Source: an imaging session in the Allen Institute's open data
# Fast and slow sheets of neurons, and a shared pause, in the visual cortex of a mouse that all but stopped answering

Two sheets of neurons in this mouse's primary visual cortex lie 38 µm apart, only three or four cell bodies, yet they tend to meet the same picture in opposite ways. Many cells in the upper sheet fire almost at once, and some fire just as abruptly when the picture vanishes. In the lower sheet nearly half the cells are suppressed at first, and the well-driven ones respond about 60 ms later. Then, a fifth of a second after each picture has gone, activity dips at every depth together.

This carried on while the mouse, which was being trained to report changes of picture, largely gave up reporting them. The session therefore shows what a column of cortex does with flashed scenes in an animal that is awake and running but seldom working for reward.

## The circuit and the experiment

In the standard account, the thalamus delivers visual signals mainly to layer 4 of the primary visual cortex (V1). Layer 4 drives layers 2 and 3 above it, and these drive layer 5 below. Inhibitory neurons shape each step, and the animal's movements change how strongly the whole circuit responds.

The mouse, a six-month-old female head-fixed on a running disc, made the calcium indicator jGCaMP8s in excitatory and inhibitory neurons alike, and the two kinds cannot be told apart here. The indicator was tethered to ribosomes, which confines it largely to cell bodies (Nature Communications 2023, PMC9899252). The microscope followed 3,309 neurons in a column 400 µm wide, at eight depths from 46 to 312 µm, about 11 times a second. Activity is given as ΔF/F, the percentage rise in a cell's fluorescence above its baseline. Differences in it are given in percentage points.

For an hour, one of eight natural images flashed for 250 ms, followed by 500 ms of grey. Each image repeated about a dozen times before another replaced it, and a prompt lick after the change earned water. On 24 changes the water came free. This was a training stage, and how familiar the images already were is unknown. Five minutes of grey screen came before and after the task, and a 30-second film played ten times at the end. Because the 4,799 flashes fell at varying moments between microscope frames, average responses can be timed much more finely than a single frame.

## 1. A fast sheet lies directly on a slow one

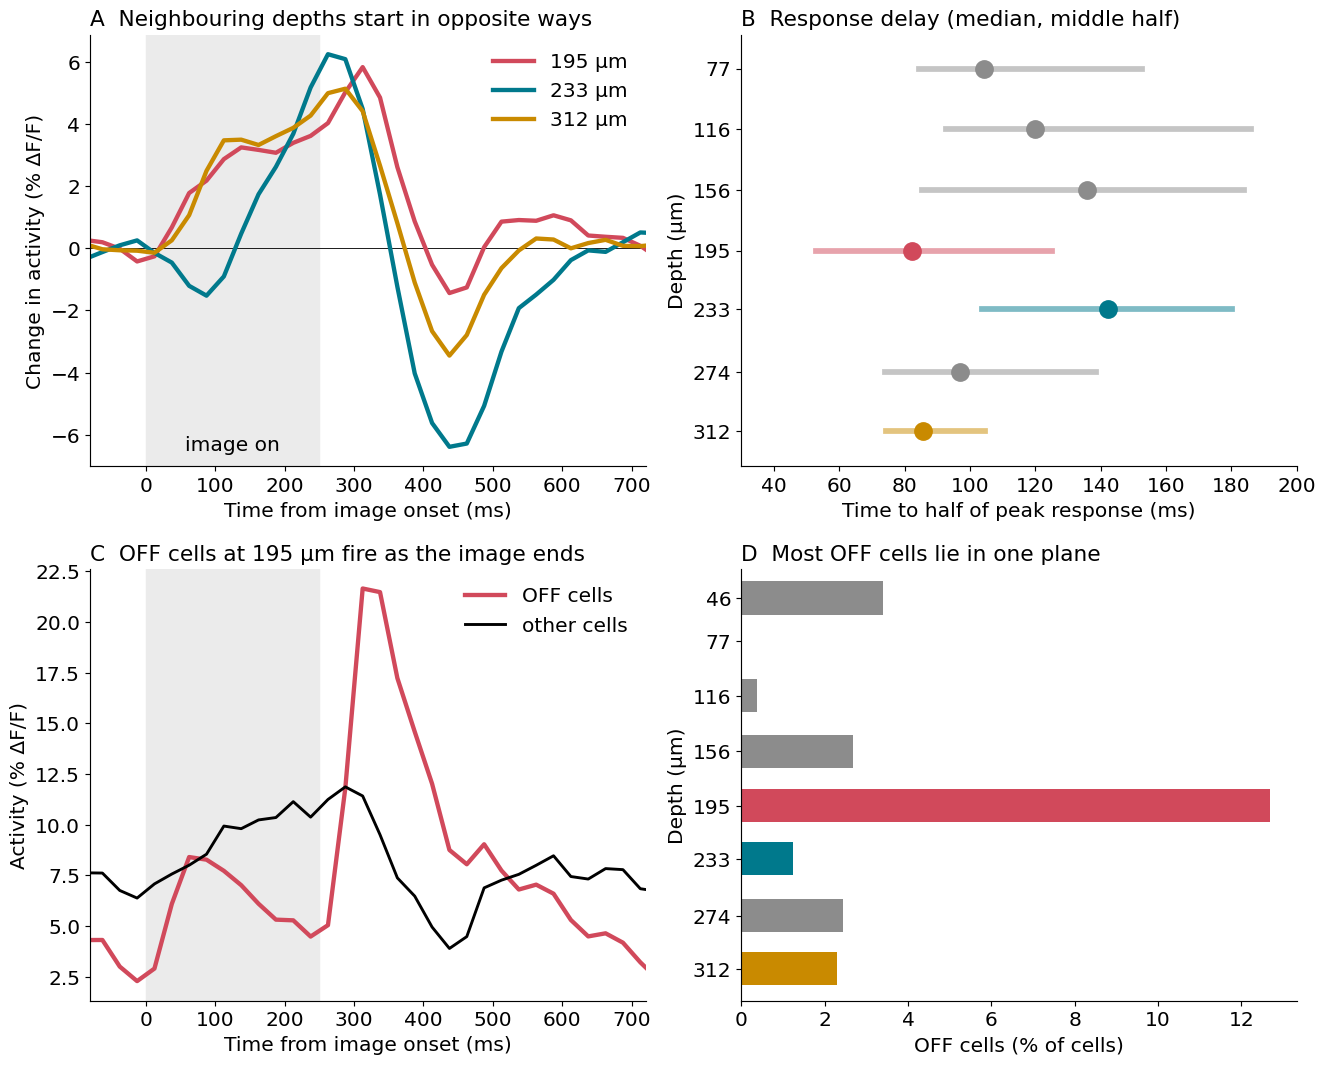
In the first 130 ms of a flash, 41% of cells at 195 µm were excited and 24% were suppressed. At 233 µm the balance was reversed, with 17% excited and 45% suppressed. The lower sheet as a whole dipped before it rose, for six of the eight images, and went on to peak as high as any in the column (panel A). It was also the busiest sheet between images, at 10% against 7% just above. Having further to fall accounts for about a third of the early contrast.

Well-driven cells at 195 µm reached half of their peak response to their best image in a median of 82 ms. Those at 233 µm took 142 ms, mostly rising slowly without a dip. Deeper cells were quick again, taking 97 ms at 274 µm and 85 ms at 312 µm. Cells between 77 and 156 µm took 104 to 136 ms (panel B). Delay thus zigzags with depth.

The fast sheet also held most of the column's OFF cells, meaning cells whose activity jumps abruptly when an image ends. Of 115 such cells, 73 lay at 195 µm. They made up 13% of that sheet, against 3% just above and 1% just below. Their activity leapt from about 5% to 22% within 50 ms and peaked 60 to 90 ms after the image disappeared (panels C and D). The screen seems to have been dimmer during images, so they may be signalling brightening as much as disappearance.

A clock error between depths cannot explain the contrast, because a faint trace of the monitor's light reached every depth at the same moment. The upper sheet led for all eight images and in all four quarters of the field. The delays were nearly identical, 80 and 139 ms, without correction for the glow of surrounding tissue, although the early dip was then smaller.

Short delays and crisp responses at both ends of a flash suggest direct thalamic input. My guess is that the cells at 195 µm receive it, while those at 233 µm first receive inhibition and then excitation relayed within the cortex. The difficulty is that 195 µm would normally be layer 2/3. However, cell bodies were already dense at 77 µm, and they changed from small and crowded to larger and sparser below 233 µm, with diameters growing from about 10.6 to 12.5 µm. That resembles the passage from layer 4 to layer 5. The cortex may have been compressed, or the depths underestimated. Alternatively, the quick cells at 312 µm are the true layer 4. Without histology, the layer names remain open.

## 2. The column pauses after each image

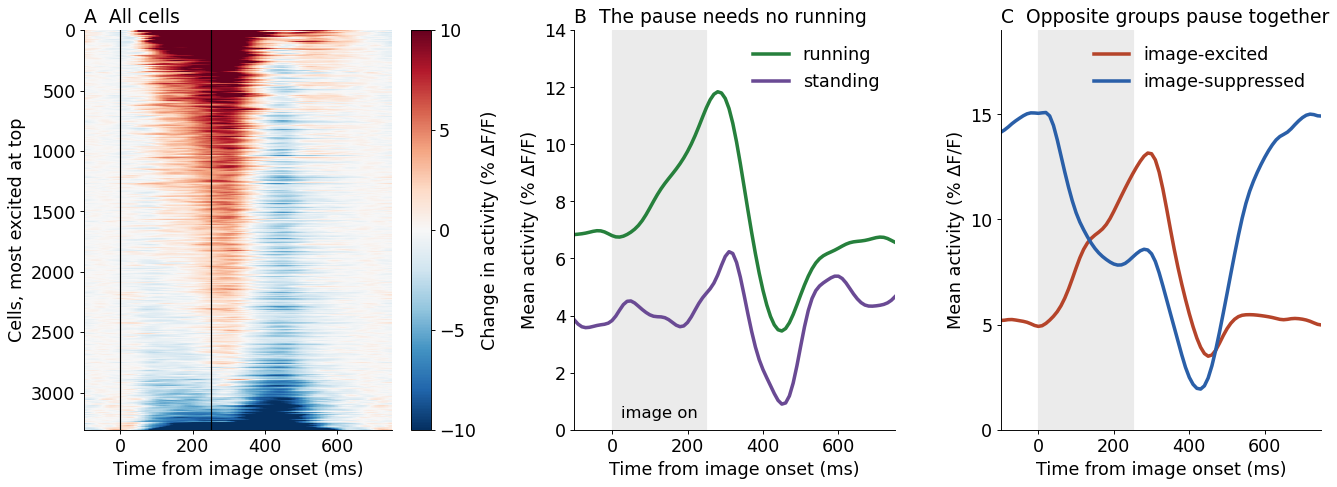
Mean activity stood at 6.5% before a repeated image and climbed to 11.3% just after the image ended. It then fell to 3.2%, half its starting level, about 190 ms after the image had gone. It had nearly recovered 100 ms later. Firing inferred from the calcium signal fell by roughly 70% at the bottom of this pause.

In all, 53% of cells dropped reliably below their pre-image level, while 14% stayed above it (panel A). The pause involved 79% of cells at 233 µm but only 30% at 77 µm. Activity fell by two thirds or more from 233 µm down, but by only a quarter in the fast sheet. The pause followed all eight images and was visible after three quarters of single flashes.

The pause is not simply fatigue in cells that have just fired. Cells that gave no response to a particular image still lost 2.3 points after it. Nor does it depend on running: it was about equally deep when the mouse stood still (panel B). It appeared in 70% of cells in uncorrected fluorescence, and in 46% when the surrounding glow was subtracted in full.

Even cells with opposite responses paused together (panel C). Averaged over all images, 61% of cells were excited and 14% were suppressed. The suppressed cells fell once when the image appeared and again when it ended, from about 15% to 2% overall. Most then climbed through the grey interval until the next image cut them off.

That climb looks like anticipation, but recovery from inhibition would explain it. These cells were already twice as active as the image-excited cells on the grey screen before the task began. In other work, VIP interneurons, which mainly inhibit other inhibitory cells, are suppressed by familiar images and ramp up when an expected image is withheld (eLife 2020, PMC7043888). Ramping also occurs in untrained mice, where it behaves like relaxation from the previous stimulus (Science Advances 2026, PMC13496207).

The pause probably reflects broad inhibition recruited by the end of the image, together with a loss of thalamic drive. The OFF cells fire at the right moment to help trigger it, but nothing here shows that they do. Every flash had the same length, so a delayed consequence of the image's onset also remains possible.

## 3. Upper cells emphasise that the image has changed

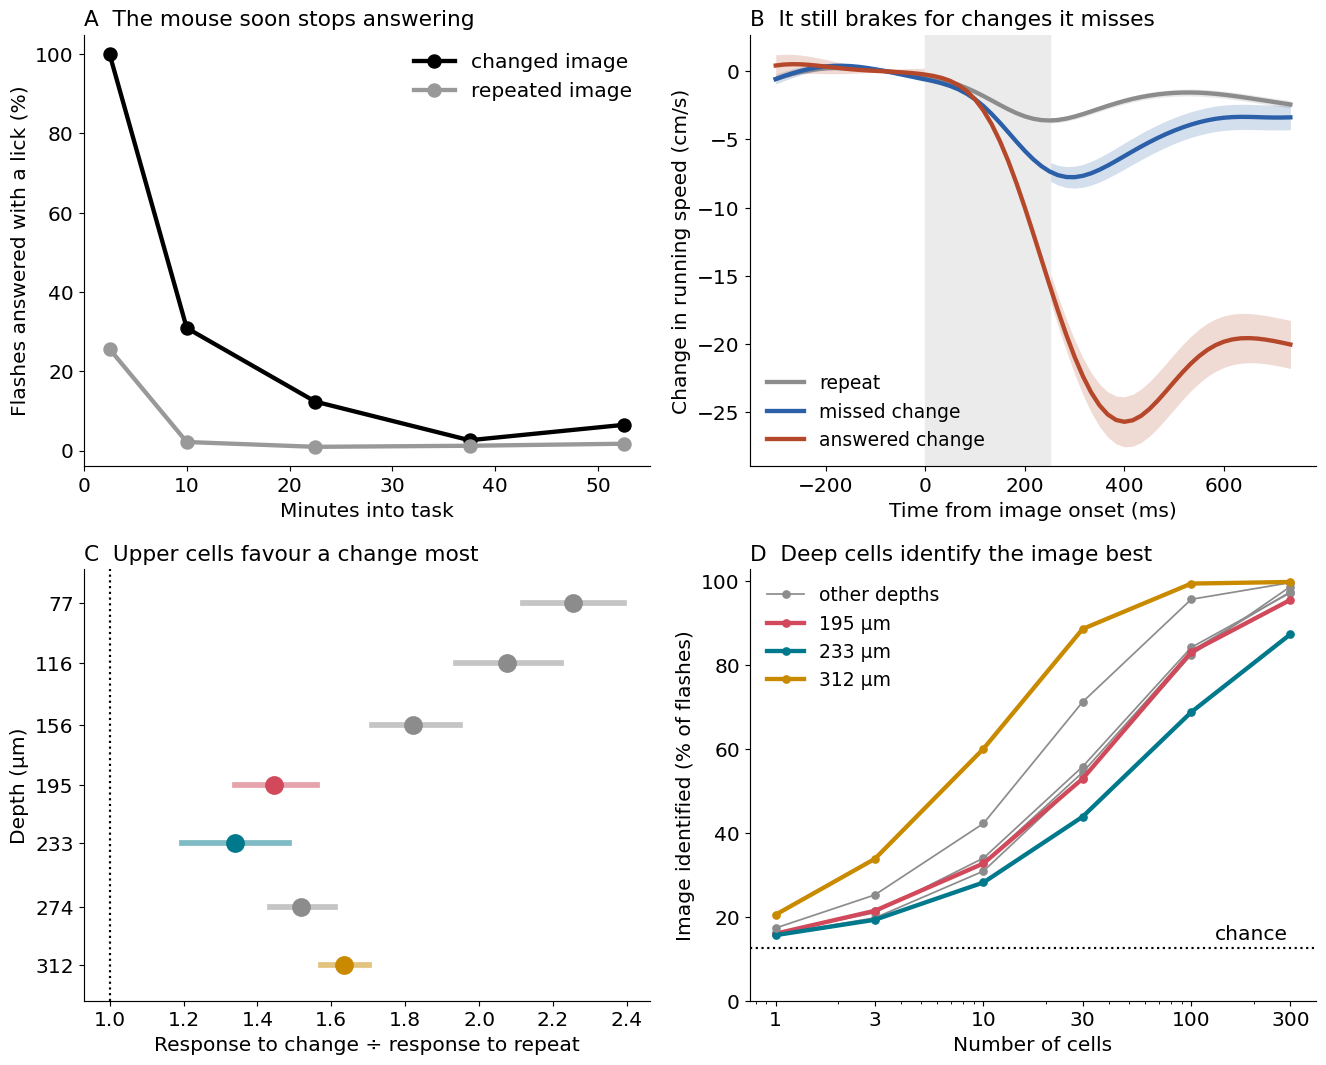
A cell's best image drove it harder on its first appearance than on its fifth to eighth. The advantage was 2.3-fold at 77 µm, 2.1-fold at 116 µm and 1.8-fold at 156 µm. It shrank to 1.4 and 1.3 in the fast and slow sheets, and rose again to 1.6 at 312 µm (panel C, with 95% intervals). Across all images, 24% of cells responded reliably more to changes and only 2% responded less.

These figures come from 234 changes that drew neither licks nor water, so drinking does not explain them. Almost all of the advantage was spent in one flash. By the second showing, responses at each of these depths were within about 13% of their settled level.

The likely mechanism is adaptation specific to the image. Synapses used by one picture would still be weakened half a second later, while a new picture arrives through fresher ones. If each relay adds some weakening, cells farther from the input should favour changes more, as the upper cells do. The slow sheet does not fit this simple scheme, since it responds late yet adapts as little as the fast one. Network models with depressing synapses can perform this task and make errors like those of mice (PLoS Computational Biology 2021, PMC8480767). No prediction of the next image is needed.

## 4. Deep cells say most clearly which image it is

The identity of the image was spread widely through the column. At least one image reliably raised activity by five points or more in 69% of cells, ranging from 36% at 77 µm to 82% at 233 µm. One hundred cells drawn at random identified the image on 89% of single flashes, and 300 cells did so on 99%. These scores come from stretches of the session that the readout had not been trained on, and chance is 12.5%.

Depth made a large difference (panel D above). Thirty cells at 312 µm scored 89%, as well as a hundred mixed cells. Thirty cells scored 71% at 274 µm, about 55% anywhere from 77 to 195 µm, and only 44% in the slow sheet. The sheet with the most responsive cells was thus the least informative.

The deepest cells won by being consistent. Their responses differed between images by about as much as those at 233 µm, but varied about half as much from flash to flash. Their advantage survived matching for cell size and for recording noise. The film also favoured deep cells, though without a dip at the slow sheet: a typical cell's response correlated between two halves of the showings at 0.27 near the top of the column and 0.71 at the bottom.

One plausible reason is that these cells pool many inputs and so average out their fluctuations. Differences in how faithfully cell types turn spikes into fluorescence could also contribute.

## 5. The mouse seldom licked, but changes still reached its legs

The mouse answered only 43 of the 299 changes that required a lick (panel A above). In the first five minutes it answered all nine, while also licking at 26% of repeats. After the first quarter of an hour it answered 7% of changes and 1.3% of repeats. It was far from drowsy, and ran during 84% of flashes.

Some unanswered changes still registered. When the mouse was running, a change that drew no lick slowed it by 6.9 cm/s, compared with 3.0 cm/s after an ordinary repeat and 21 cm/s on answered changes (panel B). The extra braking weakened in the second half of the task but was still present.

V1 likewise kept supplying the evidence. The full population identified the new image on every missed change. It also flagged 59% of missed changes as changes, at a threshold that only 1% of repeats passed. Change was much harder to read than identity. A hundred cells ranked a change above a repeat 75% of the time, and the whole population 96% of the time.

The mean response was larger on answered changes than on missed ones, 5.6 against 4.4 points. That gap vanished once the image, the time in the session and prior running were taken into account, leaving −0.1 with a standard error of 0.5. One result points the other way. The population flagged 81% of answered changes, and this stronger change pattern survived the same adjustments (p = 0.02). It was not reliable in the first 150 ms, however, so it may partly reflect the movement already under way.

Most misses therefore probably arose beyond V1, in the decision to lick. Low motivation and incomplete learning would both fit.

## 6. Running lifts the population during images and film, but not on the grey screen between them

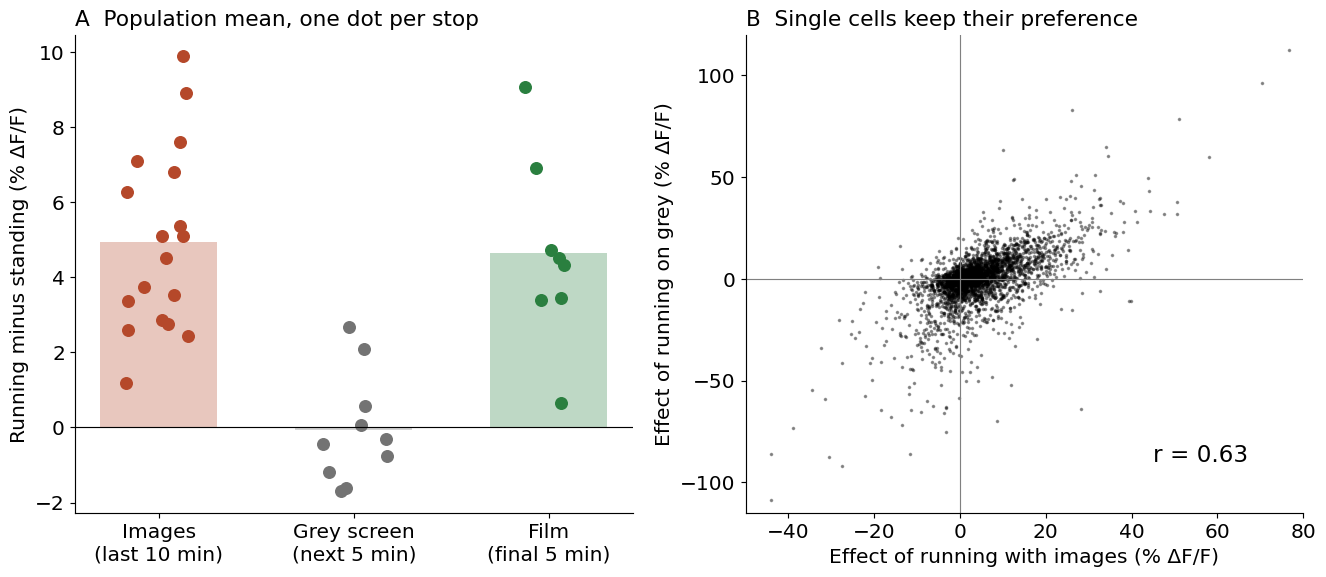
The mouse interrupted its running with stops that typically lasted about two seconds. During the task, 48% of cells were reliably more active in running than in nearby stops, and 10% were less active. Almost none passed the same test when the running record was shifted in time. Responses to a cell's best image nearly doubled, from about 13 to 23 points. The slow sheet was the most affected, with 68% of its cells boosted, against 24% at 77 µm.

The net boost came and went (panel A). In the last ten minutes of images, running raised mean activity by 5.0 points, and all 18 stops showed the effect. On the grey screen that followed, at similar speeds, the effect across ten stops was −0.1 points. When the film began it returned, at 4.6 points across eight stops. A steady drift would not produce this disappearance and return. On the grey screen before the task, however, running did add about 2 points, judging by seven brief stops, most with licking.

Individual cells still followed running on the later grey screen, but they cancelled one another. There, 14% of cells gained more than ten points and 12% lost as much, though the losses were less consistent from stop to stop. With images, the proportions were 20% and 3%. Cells kept much the same ranking in both settings, with a correlation of 0.63 (panel B).

Running speed could accordingly be read from the column. During the task, 100 cells accounted for 43% of its variance and all cells for 73%. The same readout tracked speed on the grey screen with a correlation of 0.83. Movement of the brain is unlikely to be the main cause, because running changed the cells' peaks about four times as much as their resting levels.

Running thus seems to act in two ways. It gives each cell a characteristic push up or down, and it adds a general lift that can vanish. The standing level differed most, at about 4% with images and 7% on the later grey. My guess is that patterned input recruits inhibition, which running then relieves. Earlier work found that running barely affects excitatory cells in darkness, but boosts them nearly as much on a grey screen as with gratings (eLife 2016, PMC5030095). The exception here rests on half a minute of standing and may reflect the mouse's state after the task. Pupil size was not available to separate running from arousal.

## 7. Activity without a stimulus resembles the variability of responses more than the images

The column was about as busy with nothing to see as during the task. Mean activity was 6.0% and 7.4% in the two grey periods, and 7.0% over the cycle of image and gap. Slow drifts in brightness make such comparisons rough, but they suggest that flashing images mostly rearrange when and where activity occurs.

Cells that fluctuated together on grey also tended to fluctuate together around their average image responses. Across pairs of cells, these two kinds of coupling correlated at 0.39, and hardly less with the population's overall swings removed. The match to shared image preference was only 0.05, but eight images are too few to judge by: fluctuations on eight single flashes scored no better.

Population patterns give a fairer comparison. The seven that distinguish the eight images held 0.4% of the cell-specific grey-screen variance before the task and 0.55% after it. That exceeds the 0.2% expected by chance. But the seven main patterns of flash-to-flash variability held about six times as much. An hour with these images did not make them prominent in the column's own activity.

The strongest shared pattern followed running speed, with a correlation of about 0.7. Yet discounting speed left the pairwise match at 0.37, so other movements, internal state or local wiring probably supply much of it. Because these fluctuations fall mostly on other combinations of cells than those that distinguish the images, V1 can carry both at once.

## How far this reaches

These results come from one column in one mouse, with one plane at each depth. The timings, fractions and readouts are measured, while the thalamic input, inhibition and synaptic weakening offered to explain them are not. The result most worth testing in other animals is the sharp step between 195 and 233 µm. If it holds, averaging over a few tens of micrometres of cortex can merge two populations that begin their response to a picture in opposite directions.

